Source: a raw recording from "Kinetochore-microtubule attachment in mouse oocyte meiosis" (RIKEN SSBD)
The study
The authors examine how the stability of attachments between kinetochores and spindle microtubules is regulated in mouse oocytes during meiosis I, looking at Aurora B/C kinase, PP2A-B56 phosphatase and the stretching of bivalents (paired homologous chromosomes).

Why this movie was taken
It is one of a set of recordings of oocytes expressing mNeonGreen-Nsl1 (Nsl1 is a kinetochore protein), PP2A-B56ε-mNeonGreen, or PP2A-B56ε-mNeonGreen-Nsl1, a fusion of the phosphatase subunit to Nsl1. Which one this oocyte had is not recorded. Left panel: green is the fusion, magenta is H2B-mCherry (chromosomes), a maximum projection of 17 confocal planes 1.5 µm apart, so depth is lost. Right panel: transmitted light, middle plane only. Field 30 µm, 0.068 µm per pixel; 90 frames about 10 min apart, 0 to 891.7 min. The meiotic stage at the first frame is not recorded. Jumps of the whole field are probably the microscope re-centring. Images are smoothed, gamma 0.8, with one fixed contrast per channel; a weak channel can show mostly background, and bleaching is uncorrected. Nobody chose this recording for what it shows; it may be uneventful.

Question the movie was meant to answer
Where is the green fusion over time, and how do the chromosomes behave in an oocyte expressing it?

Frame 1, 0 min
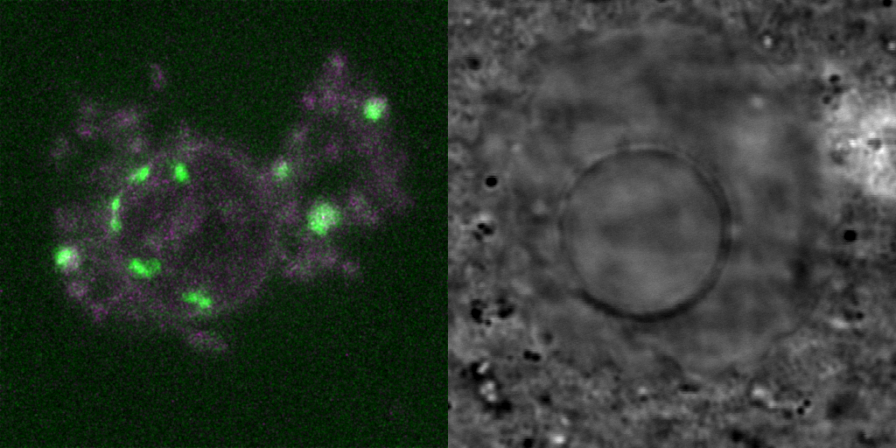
This is a fully grown mouse oocyte still in prophase I arrest, with its nucleus, the germinal vesicle, intact. In transmitted light the nucleus is a smooth, organelle-free area more than 20 µm wide within granular cytoplasm, and the sharp 11 µm sphere inside it is the nucleolus. H2B-mCherry marks weak, uncondensed chromatin, part of it rimming the nucleolus and part in clumps extending through the nucleoplasm.

The fusion is concentrated in a few bright foci, several against the nucleolus and others on outlying chromatin. These are probably clustered centromeres: in mouse oocytes, pericentromeric heterochromatin gathers into chromocentres, many beside the nucleolus. Centromere enrichment this early fits a fusion carrying Nsl1, a subunit of the Mis12 complex, but does not identify the construct. The largest rounded focus could be a big chromocentre or an aggregate of overexpressed protein.

Normally, Cdk1 activation breaks down the nucleus, chromosomes condense into 20 bivalents, and a spindle forms. Aurora B/C phosphorylates kinetochore proteins to destabilise microtubule attachments; PP2A-B56 opposes it, and stretching of bivalents accompanies stable attachment. The experiment asks whether the fusion stays at kinetochores and whether chromosomes align and segregate. No spindle attachments can exist yet, because chromatin remains enclosed in the nucleus.

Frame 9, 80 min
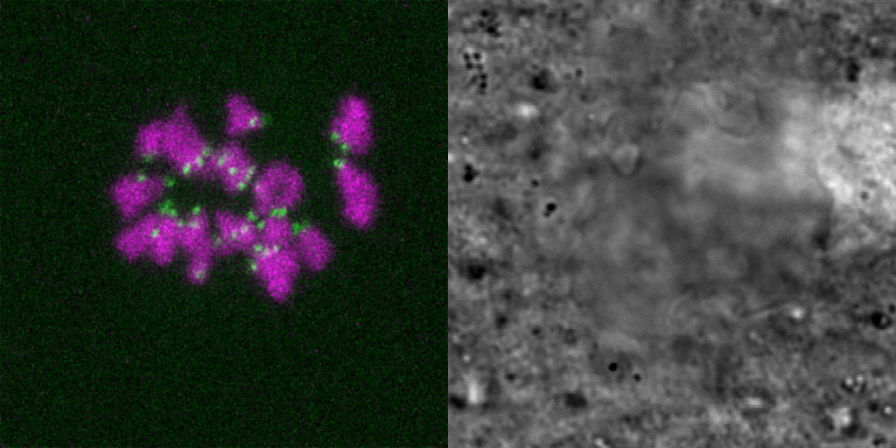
The oocyte has left prophase arrest and entered meiosis I. Between 40 and 50 min the nuclear outline blurs and the nucleolus shrinks from 11 to about 9 µm; by 70 min almost nothing of it remains, as expected when Cdk1 activation dismantles both. Chromatin draws into thin strands by 50 min, then into thick, separate bodies by 70 min that shorten further by 80 min, one clearly a ring, as bivalents joined by crossovers can be. H2B-mCherry brightens most between 50 and 60 min while its total signal hardly changes, so compaction is the likely cause.

The fusion abruptly leaves the centromere clusters as the nucleus opens. At 40 min it also fills the nucleoplasm; by 50 min that haze has largely gone and the foci have lost about four-fifths of their signal. A nuclear pool probably diluted into the cytoplasm, and phosphorylation may have released bound protein. What remains partly recovers by 70 min as many small dots, some paired, on the chromosomes. This fits chromocentres separating into individual kinetochores and weakens the aggregate idea for the largest focus, where chromatin strands converge at 50 min. Many dots now face the interior of the chromosome group, probably toward a forming microtubule mass; microtubules are unlabelled, so attachment cannot be judged.

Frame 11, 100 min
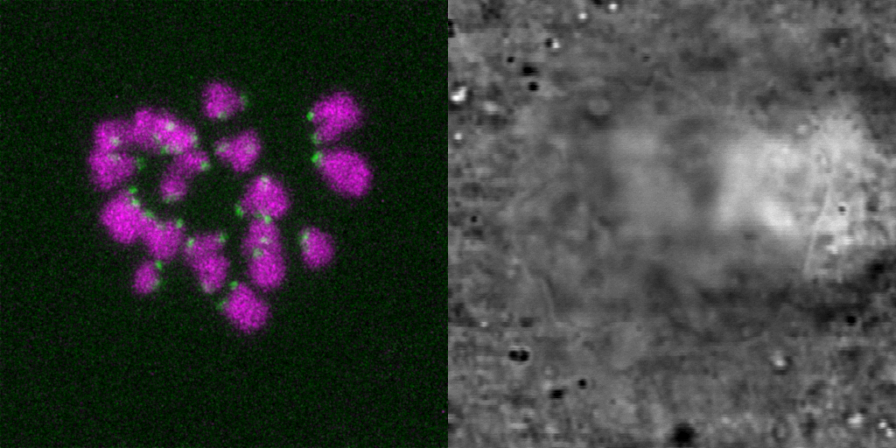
The bivalents are spreading apart and becoming more compact, arranged around a chromosome-poor interior. Over 20 min the group widens from about 14 to 17 µm in its shorter dimension. Bodies that were pressed together or angular become separate and rounded, while the two outlying bivalents stay apart from the rest. The oocyte is probably in early prometaphase: in other mouse oocytes, a growing microtubule ball pushes bivalents to its surface before the spindle becomes bipolar.

The fusion remains in discrete kinetochore dots, most facing inward, including those on the outlying pair. Several bivalents carry two dots on the same inner side, little separated. Their homologous kinetochores are therefore probably not yet pulled toward opposite poles, and no bivalent is clearly stretched. This strengthens the idea of a central microtubule mass, although a flattened projection can hide depth. Transmitted light shows smooth, granule-poor cytoplasm around the chromosomes but no definable spindle.

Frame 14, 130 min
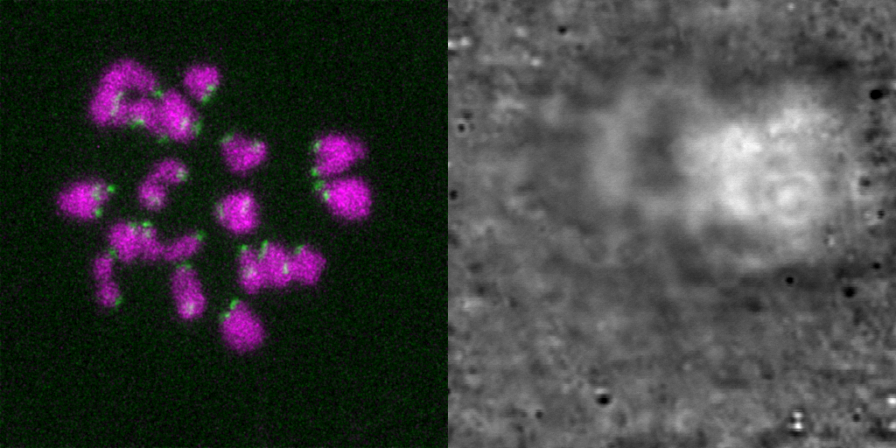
The bivalents keep spreading through early prometaphase and show no sign of alignment. Over 30 min the group grows steadily from about 17 by 19 µm to 20 by 21 µm, opening gaps between bodies. Neighbours still regroup: two lower bivalents that were separate at 120 min touch in a row by 130 min. An enlarging microtubule ball carrying bivalents on its surface would explain this. Those seen over the middle could then lie above or below it, since the projection hides depth.

The fusion stays at kinetochores without a clear change in brightness. Most peripheral dots still face inward, but at least two slender bivalents carry dots at opposite ends, so the earlier same-side arrangement is not universal. Their dots stay about 3 µm apart without progressive widening and point along different axes. These bivalents are therefore probably not under sustained bipolar tension, and the slender form may reflect crossover position. The smooth cytoplasm persists without a recognisable spindle.

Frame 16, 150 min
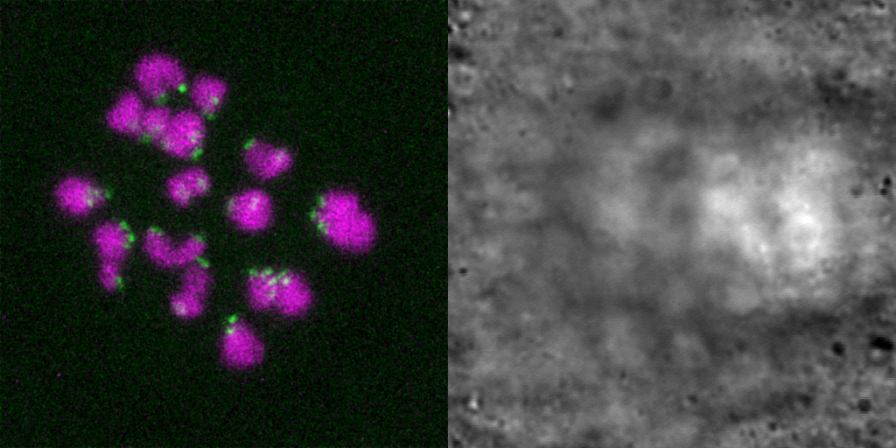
The oocyte remains in prometaphase, with bivalents turning and regrouping locally but not congressing to a plate. Expansion has slowed: the group now spans about 21 by 21 µm, only slightly more than at 130 min, so the outward push from the presumed microtubule ball may be nearing its limit. Two bivalents on one flank merge into a single outline, and a row of three on the lower side condenses into two overlapping bodies; contact or overlap in depth could explain either.

The fusion still marks inward-facing kinetochore dots, including the cluster along the merged pair's inner edge. One bivalent becomes clearly U-shaped, with dots at both tips pointing the same way. Opposite-end kinetochores can therefore reflect bivalent shape rather than opposing pull, supporting the earlier view that tension is weak. No bivalent stretches progressively, and transmitted light shows no definable spindle.

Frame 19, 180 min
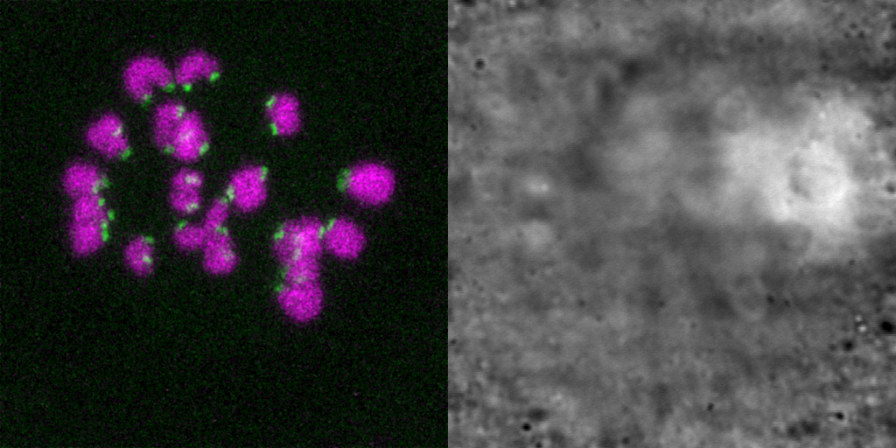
The oocyte stays in prometaphase, but its bivalents are now being rearranged more actively. The group keeps its width (about 22 µm) while its other dimension falls from about 21 µm at 160 min to 18 µm at 180 min. The presumed microtubule ball has therefore stopped pushing bivalents outward in all directions. It may be starting to elongate, or the group may be tilting in depth. Merged outlines on the right and lower flanks resolve into separate bodies at 170 min, then some overlap again, so these contacts are loose.

The fusion remains at kinetochores, mostly facing inward, as along a row of three peripheral bivalents. One central bivalent turns until its dots lie at opposite sides, their separation rising from roughly 1.6 to 2.7 µm. This could be early bi-orientation or simply rotation into view. A smaller neighbour swings nearly upright with its dots still about 2 µm apart, which favours reorientation without strong tension. No plate forms.

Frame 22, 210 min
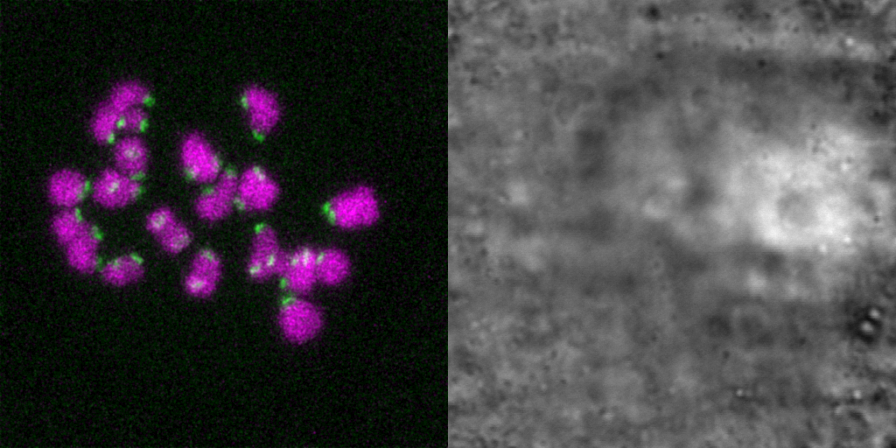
The oocyte remains in prometaphase: its bivalents turn and exchange neighbours, but none congress to a plate. The group keeps almost the same span (about 22 by 18 µm), so the narrowing seen by 180 min has not continued and elongation of the presumed microtubule ball gains no support. A merged pair separates at 190 min, its smaller member joining the upper flank, while the lower-right cluster partly opens to reveal a slender bivalent by 210 min.

The fusion stays at kinetochores. The central bivalent considered for early bi-orientation rotates, but its dots remain about 2.4–2.6 µm apart, favouring reorientation over growing tension. Its slender neighbour swings away from upright with dots still near 2 µm apart. The isolated upper bivalent becomes more angular as its inward-facing dots separate from about 1.8 to 2.5 µm, mostly in the last step, possibly from local pulling or tilt. Bivalent axes share no direction, so a common bipolar pull is probably still absent, as expected roughly 2.5–3 h after nuclear breakdown.

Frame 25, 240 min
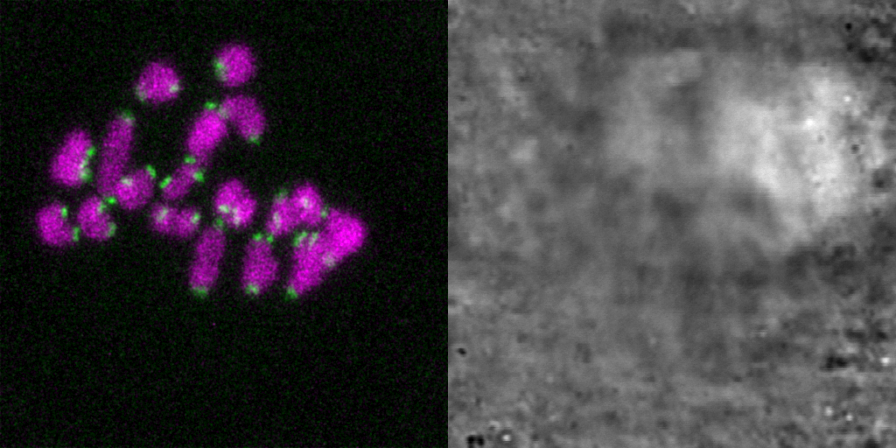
The bivalents have begun to bi-orient, the clearest change since chromosomes spread in early prometaphase. One lower bivalent keeps its dots about 2 µm apart until 220 min, then stretches to about 2.9 µm at 230 min and 4.8 µm at 240 min. A central bivalent widens sooner, from about 2 to nearly 5 µm by 230 min, then reads about 4 µm, so its tension may fluctuate or it may have tilted. By 240 min, at least four bivalents are elongated along broadly similar axes with kinetochores at opposite ends, which simple rotation explains poorly.

The presumed microtubule ball is therefore probably becoming a bipolar spindle, although transmitted light shows no clear outline. The chromosome-poor interior fills in as bivalents gather into a loose band, but there is no plate: the upper bivalents lie outside it, one still with both dots on the same side. The fusion marks kinetochores on stretched and unstretched bivalents alike. Its summed kinetochore signal is now about 1.7 times that at 130 min, while its diffuse cytoplasmic signal has fallen by more than half. Bleaching alone would not make the two diverge; kinetochores are probably accumulating the fusion as the free pool shrinks.

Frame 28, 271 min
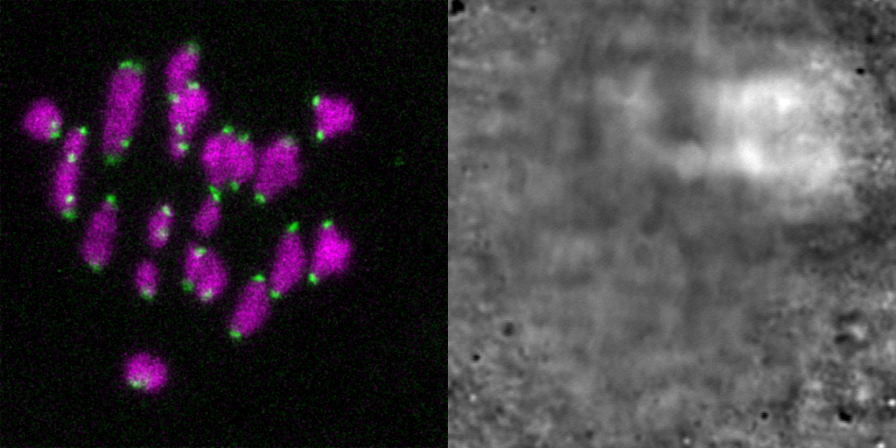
The presumed spindle is now clearly acting as a bipolar structure, but its bivalents are stretching without congressing. At 250 min they are still crowded. By 260 min most lie nearly parallel with kinetochores at opposite ends, and the group grows along this shared axis from about 17 to 23 µm, its width little changed. The 240 min band was therefore not a developing plate; spindle elongation could have dispersed it.

The longest bivalent's end-to-end kinetochore distance rises from about 5.5 to 6–6.5 µm, then holds, consistent with strong opposing pull. A two-lobed body at 240 min probably becomes two small aligned bodies separated by a gap at 271 min. Its homologues may be separating early, or a thin connection may be undetected.

The lowest bivalent moves outward with both dots on its outer face at 260 min, suggesting attachment to one pole. Other outliers keep dots facing inward. The fusion stays on kinetochores throughout, so its loss cannot explain these differences.

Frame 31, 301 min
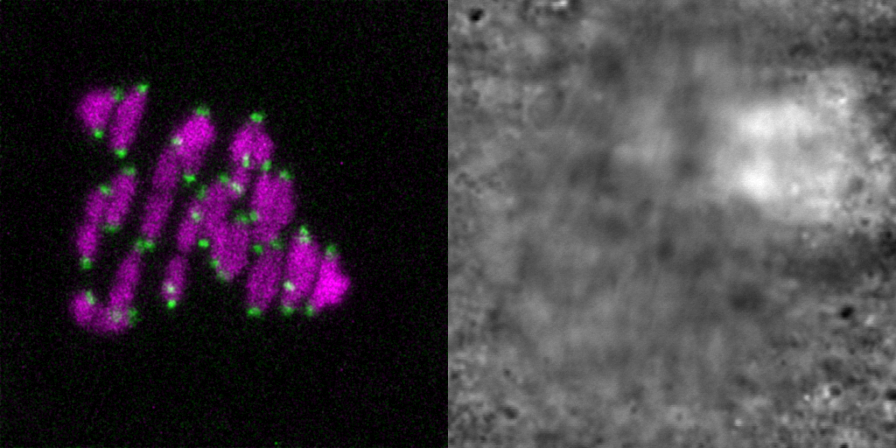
The bivalents are now congressing: the dispersal along the presumed spindle axis reverses while tension persists. The group still spans about 24 µm along that axis at 281 min, then shortens to 21 µm at 291 min and 17 µm by 301 min, as its width falls from 22 to 19 µm. It remains staggered, so this is not yet a plate.

The lowest bivalent shows the clearest correction. Its kinetochores, facing away from the group at 271 min, face inward on a U-shaped body by 281 min, before it moves up to touch a neighbour by 301 min. Error correction could have released a wrong attachment, but rotation is also possible. One right-hand outlier joins the group with its kinetochores spread along the spindle axis (about 3.7 to 4.4 µm) and its chromatin bulging sideways, fitting bi-orientation at the spindle surface.

The longest bivalent reaches roughly 7 µm, so gathering does not reflect relaxation. Crowding leaves early homologue separation unresolved. The fusion remains at kinetochores.

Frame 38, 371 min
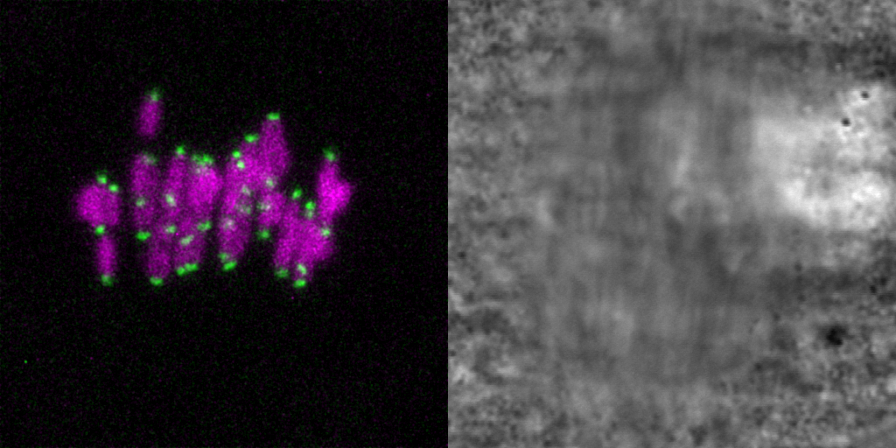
The bivalents are gathering into a loose, metaphase-like band, with their kinetochores still pulled toward opposite poles. Leaving out one outlying body, the group shortens along the spindle axis from about 17 to 11–12 µm, mostly by 351 min, then holds. Kinetochore dots increasingly sit at the band's two outer edges, though inner dots and staggering show alignment is incomplete. The shared axis swings by up to about 10° between frames without a steady turn, so the presumed spindle may rock slightly; faint parallel streaks in the smooth cytoplasm may be its fibres.

The U-shaped bivalent appears to open into a straight body along this axis by 321 min, strengthening the case for attachment correction. The right-hand outlier also moves to mid-band by 341 min.

From 351 min, a small body stands beyond the upper edge, with fusion signal only at its poleward tip and a gap beneath. It is probably one homologue, either prematurely separated or joined by a connection too thin to detect. Because most bivalents stay in the band, this is not anaphase. The fusion remains at kinetochores, where its summed signal, now about twice that at 130 min, has nearly levelled off; the cytoplasmic signal has faded close to the display floor.

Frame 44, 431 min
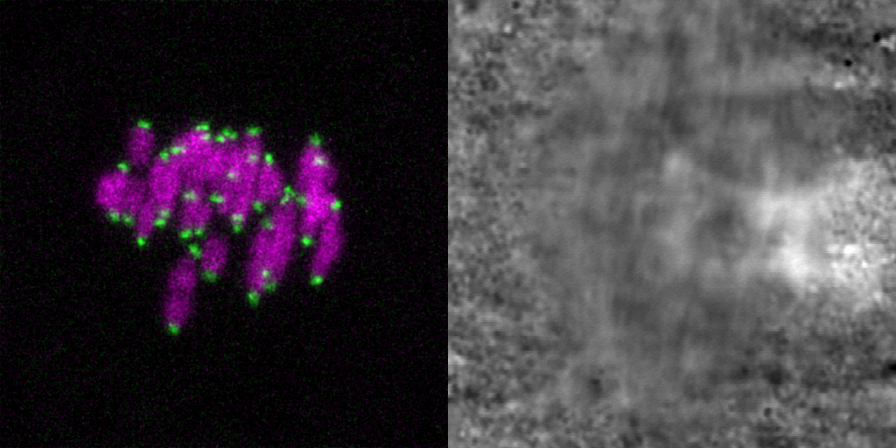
The spindle is holding the bivalents under tension near its middle, but alignment improves only in part. Across the central group, fusion-marked kinetochores form two opposing rows about 5 µm apart by 421 min, the most plate-like arrangement so far. The plate does not take in every chromosome: from 391 min, two neighbouring bodies project below it, and one shifts further toward the lower pole by 431 min. Stretching alone is therefore not enough to centre them; unequal pulling or unstable attachments could explain the offset.

The small body above the band returns by 391 min, closing its gap, and later overlaps a slender neighbour. It was not moving steadily to the pole. A hidden connection to its partner or recapture as an unpaired chromosome both remain possible, because projection overlap obscures which kinetochores belong together.

There is no anaphase about 6.4 h after nuclear breakdown, which is not unusual in mouse oocytes. The fusion remains at kinetochores, on aligned and offset chromosomes alike.

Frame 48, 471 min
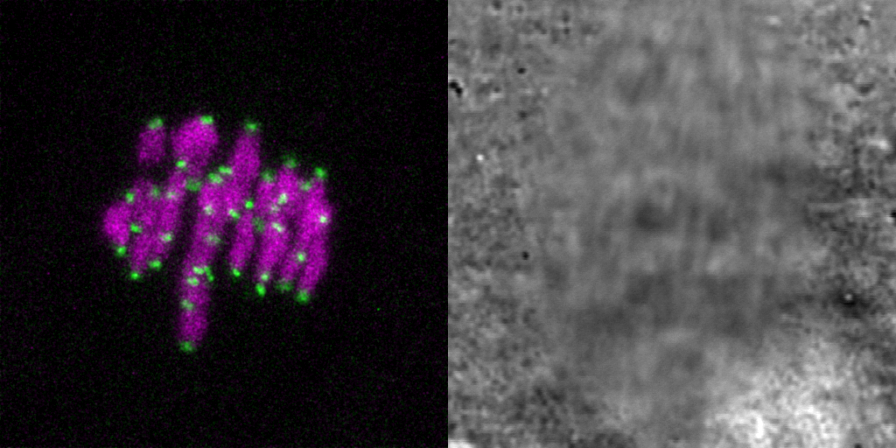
The spindle keeps most bivalents stretched along one axis but still does not hold them all at its middle. Alignment improves on the right: bodies offset at 431 min form a tight row of slender, parallel bivalents by 461 min, with fusion-marked kinetochores mainly at opposite edges. Parallel streaks along the same axis in transmitted light support a bipolar spindle.

Elsewhere the band becomes more staggered. A broad body rises out of its upper edge from 441 min and stands well above it by 471 min, while the lower projecting body draws partly in at 451 min, then reaches out again. Such back-and-forth movement fits chromosomes under fluctuating, unequal pulling rather than anaphase, which would carry all homologues apart.

The small upper body still has fusion signal only at its poleward tip. The gap beneath it closes and reopens, so whether it is unpaired remains unresolved. About 7 h after nuclear breakdown, the fusion remains at kinetochores.

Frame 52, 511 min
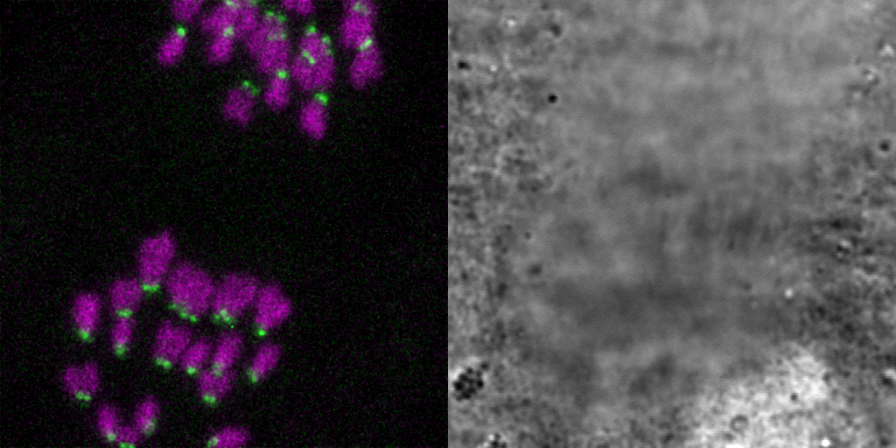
The oocyte enters anaphase I: between 501 and 511 min its homologues move to opposite poles, leaving about 6 µm clear of chromatin between the groups. Probably APC/C activated separase, which cut arm cohesin and resolved the crossover links. Chromosomes in each group trail behind fusion-marked kinetochores that face the pole, and several carry closely paired dots, as expected when sister kinetochores travel together.

The bivalents never formed a single plate. The long projecting body draws in by 491 min, but the bivalents stay in two overlapping tiers. At 501 min a small body with signal only at its poleward tip lies below the rest, either an early-separating homologue or one pulled ahead. Chromosomes then segregate in staggered ranks, the lower group spread over more than 14 µm. Meiosis I is known to proceed despite rare misaligned bivalents (PMC3898714).

No chromosome visibly lags in the gap, but both groups leave the field, so equal segregation cannot be checked. The fusion remains at kinetochores, so its presence did not prevent anaphase, about 7.7 h after nuclear breakdown. Its dots dim by about a quarter in this step, perhaps as mitotic-type phosphorylation starts to reverse, although focus could contribute.

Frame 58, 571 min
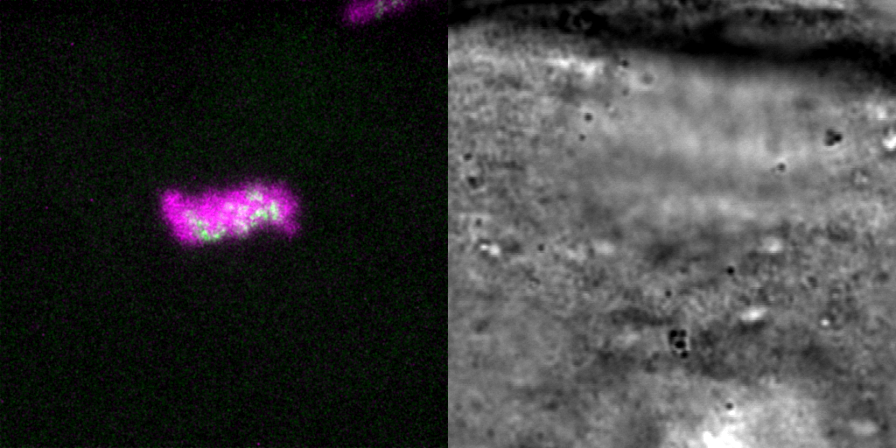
The oocyte completes the separation of anaphase I and encloses one set of homologues in the first polar body. By 521 min the gap between groups has widened from about 6 to 18 µm, and the upper group overlies a rounded compartment beyond a newly visible cell boundary. Spindle elongation and asymmetric cytokinesis would explain both. By 571 min polar body chromatin reappears beyond this boundary.

The retained chromosomes pull together: the staggered ranks become a crescent about 10 µm wide by 531 min, then a compact bar. They never visibly decondense, fitting direct entry into meiosis II, which mouse oocytes make without rebuilding a nucleus. Crowding probably raises the H2B-mCherry signal.

The fusion stays on kinetochores but is partly lost and regained. Relative to H2B-mCherry, its signal on the retained set at 531–551 min is about 60% of that at 501 min, then returns to that level by 571 min. Partial kinetochore disassembly between divisions and rebuilding as Cdk1 activity returns could explain this. The dots lie mainly along the pole-facing edge until 551 min, then spread through the bar by 571 min, so kinetochores may be reorienting as a second spindle forms, although tilt could look similar. Diffuse cytoplasmic signal also begins to rise. Merged chromosomes prevent counting, so equal segregation remains untested.

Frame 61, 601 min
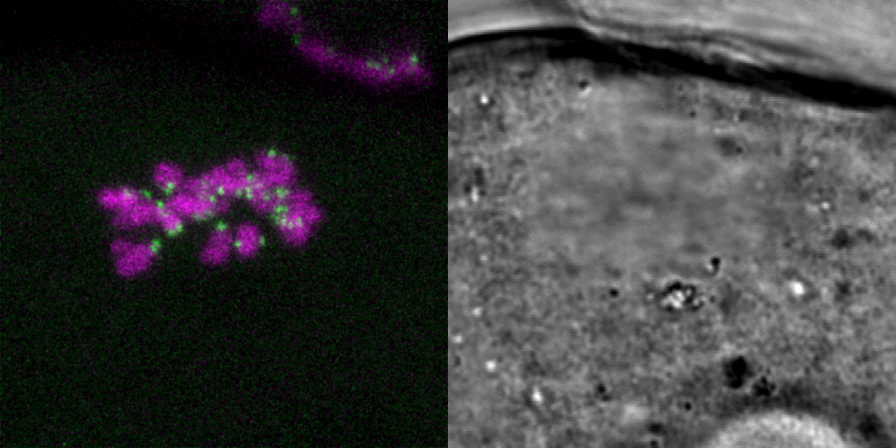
The retained chromosomes are reopening into what is probably meiosis II prometaphase, as the compact bar left by anaphase I loosens. The group stays about 10 µm long until 581 min, when lobes begin to project from it. It then widens to about 12 µm by 591 min and 15 µm by 601 min, curving into an open arc with three lower chromosomes almost separate. Newly assembled microtubules probably push and pull the chromosomes apart. The surrounding cytoplasm is smooth, but no spindle outline is clear. H2B-mCherry dims as chromosomes spread out of the dense mass, with no sign of a nucleus re-forming.

The fusion stays in discrete kinetochore dots. On the lower chromosomes these face the arc's hollow or the neighbouring group, resembling the inward orientation of early meiosis I and strengthening the idea of kinetochore reorientation. No plate has formed.

Across the cell boundary, the polar body's chromatin forms a dimmer, curved strand that also keeps fusion dots. Overlap and cropping still prevent a chromosome count.

